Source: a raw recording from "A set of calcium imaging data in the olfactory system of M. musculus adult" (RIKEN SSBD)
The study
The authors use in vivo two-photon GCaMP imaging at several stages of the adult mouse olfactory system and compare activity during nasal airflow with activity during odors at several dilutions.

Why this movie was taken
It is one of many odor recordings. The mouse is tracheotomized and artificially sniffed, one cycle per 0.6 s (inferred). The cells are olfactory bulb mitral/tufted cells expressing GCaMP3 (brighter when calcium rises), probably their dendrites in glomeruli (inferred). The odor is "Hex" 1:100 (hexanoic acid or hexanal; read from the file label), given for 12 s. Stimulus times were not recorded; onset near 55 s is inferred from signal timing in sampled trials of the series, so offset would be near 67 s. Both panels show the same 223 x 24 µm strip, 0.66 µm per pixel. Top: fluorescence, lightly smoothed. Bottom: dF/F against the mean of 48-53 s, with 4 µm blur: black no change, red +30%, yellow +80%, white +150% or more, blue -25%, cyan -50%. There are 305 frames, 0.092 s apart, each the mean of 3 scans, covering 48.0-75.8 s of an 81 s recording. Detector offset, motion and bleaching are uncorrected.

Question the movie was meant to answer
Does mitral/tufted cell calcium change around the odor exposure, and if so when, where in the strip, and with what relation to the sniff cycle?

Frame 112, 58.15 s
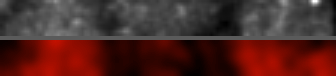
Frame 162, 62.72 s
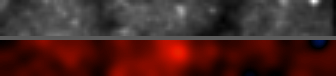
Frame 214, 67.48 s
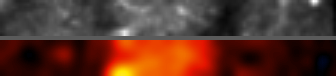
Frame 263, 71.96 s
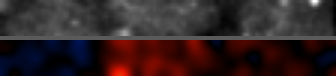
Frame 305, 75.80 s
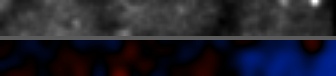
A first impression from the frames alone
The late response climbs and falls in discrete steps with plateaus. Frames: the kymograph through the edge spot shows abrupt transitions near 62.8-62.9, 64.0, 65.2 and 67.4 s, then downward near 69.1 and 71.9 s, with near-flat levels between some of them. Smooth receptor adaptation or odor clearance would predict a graded curve. Inference: coupled mitral/tufted tufts may switch between self-sustaining firing states (dendrodendritic excitation, gap junctions), or separate cells may join and leave one by one. The first three upward steps lie roughly two sniffs apart, so transitions might be gated by the sniff, though this was judged by eye.

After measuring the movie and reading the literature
Late odor response climbs by uneven, non-discrete jumps
In one odor-processing unit of the mouse olfactory bulb, activity built up unevenly during a 12-second odor and rose most steeply near the inferred end of the odor in four of four trials, but the trace does not establish a climb through fixed levels.

What cannot be tested comes first. Stimulus times are not recorded, odor duration never varies, and cells are not resolved, so neither an offset response nor switching between firing states can be proved here.

The abrupt changes are in the fluorescence. In the edge spot rises of 0.30, 0.48 and 0.72 dF/F over 0.27 s occur at 62.8, 65.2 and 67.4 s, and falls at 69.0 and 71.9 s (baseline SD 0.064). In-plane motion and saturation are small. Averaging and blur would soften steps, but the color scale of the kymograph exaggerates them.

Whether these are discrete steps is unsettled. Step models have lower BIC than smooth-plus-ripple models in 8 of 8 traces, which goes against a purely smooth curve. Yet only 3 of 8 traces beat surrogates, none in the featured movie, while a synthetic staircase did so in 20 of 20 runs. Level changes beyond noise on 10-18 of 22 sniffs, so the plateaus are mostly not flat; against this, a level near 1.0 recurs before offset in 4 of 4 trials. A sniff-gated staircase is worse than free steps in 7 of 8 traces, though better than a smooth curve in 5 of 8. Large rises show no significant common phase, but edge falls do, and so do middle rises when small ones are counted.

The repeatable result is simpler. In 4 of 4 trials the territory climbs slowly and its largest rise comes at 66.98-67.43 s in an unrestricted search. Two other measures put the largest edge rise near 65 s in one trial each. In the middle body it lies 0.07-0.35 s after left onset plus 12 s. The natural reading is a response to odor offset, but a fixed delay from onset fits equally, and the left territory falls then in only 3 of 4 trials and the right in 2 of 4.

An earlier edge-spot rise near 65.5 s also aligns across trials (p=0.007), but not in the middle body (p=0.83). Some changes are local in the main movie, 0.56 in the edge spot against 0.06-0.20 elsewhere, suggesting separate dendrites; in other2 the change maps are all similar (0.81-0.90), which suggests common scaling.

The nearest paper opened, PMC8059884, reports slow facilitating drive onto mitral/tufted dendrites, including with hexanoic acid; offset responses are known (PMC3578271, PMC6397952). What is left is the particular course in one territory. The source paper could not be read.

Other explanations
1. Self-sustaining discrete states of coupled tufts. For: steps have lower BIC in 8 of 8, 3 of 8 pass the surrogate test, and a level near 1.0 recurs in 4 of 4 trials. Against: many steps needed, correlated residuals, occupied intermediate levels, 5 of 8 traces fail the surrogate test. Nothing tests self-sustained firing. About 12%.
2. Different cells join and leave. For: in main the 65.12 s rise is 0.56 in the edge spot and 0.06 in a second spot, while the 62.6 s rise is 0.23 in both; the 71.9 s fall is 0.56 in the edge spot and 0.10-0.20 elsewhere. Against: in other2 all change maps correlate at 0.81-0.90, consistent with one pattern scaling up and down; the 67 s jump is territory-wide; cells are not resolved. About 40% as a contributor, compatible with the main explanation.
3. Sniff-gated staircase. For: better BIC than smooth in 5 of 8 traces, and than free steps in 1 of 8 (edge of other3). Against: worse than free steps in 7 of 8; large rises have no significant common phase. About 15%.
4. Fixed delay from odor onset instead of an offset response. Fits the 67 s timing equally; not separable. About 25% for that jump.
5. Motion, focus or display. In-plane motion excluded as main cause; axial motion has no structural channel, though the change is confined to one territory. About 3%.

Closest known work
Nearest: PMC8059884 (opened at passages). Multi-inhalation glutamate signals onto mitral/tufted dendrites include slow facilitating rises (hexanoic acid is an example) and prolonged increases after offset; calcium correlates with glutamate. Same: compartment, slow facilitation, possibly odor. Differs: 2-4 s odors, no steps or steep late jump in the passages read. Left as new here: only the uneven course over a 12 s exposure and the steepest rise near its inferred end, in one glomerulus-like territory.
PMC3578271 (opened at passages): true offset responses in juxtaglomerular neurons, shown by varying duration, the test missing here.
PMC6397952 (opened at passages): some mitral/tufted cells signal concentration decrements; spikes, no slow climb.
PMC3610170 (opened at passages): GCaMP2 mitral/tufted dynamics; apparent offset responses may come from sniff bursts in awake mice. Sniffing here is regular (0.5965 s).
PMC8275716 (opened at passages): not informative.
Mitral bistability in slices: known from memory only; no paper found.

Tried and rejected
Fixed-phase per-sniff transients with nonnegative amplitude: much worse (BIC -470 against -630, main edge). Free-time decaying transients: worse than the best step model for 4 of 4 edge traces and 3 of 4 middle traces, better in one (other2 middle, -860 against -844). Ramps and kinks: worse than the best step model in all traces, sometimes narrowly. These results favor abrupt changes and go against a purely smooth curve.
My surrogates keep the residual spectrum, so they are conservative; the control shows they detect an ideal staircase, not weaker or mixed steps. The first change-point script failed on syntax.
Corrected from my first draft: I had called the 67 s jump the largest without an unrestricted search, and had said that earlier jumps never align; a check supports the first with the exceptions listed and contradicts the second for the edge spot.
Processing: averaging three scans and blurring smooth in time and space and cannot create steps, but the color scale exaggerates them (red channel saturates between 0.5 and 0.8 dF/F, then green alone changes). Traces came from the gamma-inverted, 8-bit, lightly smoothed top panel; raw scans and the remaining 5 s of the recording were not available. Offset is not subtracted, so dF/F sizes are relative.

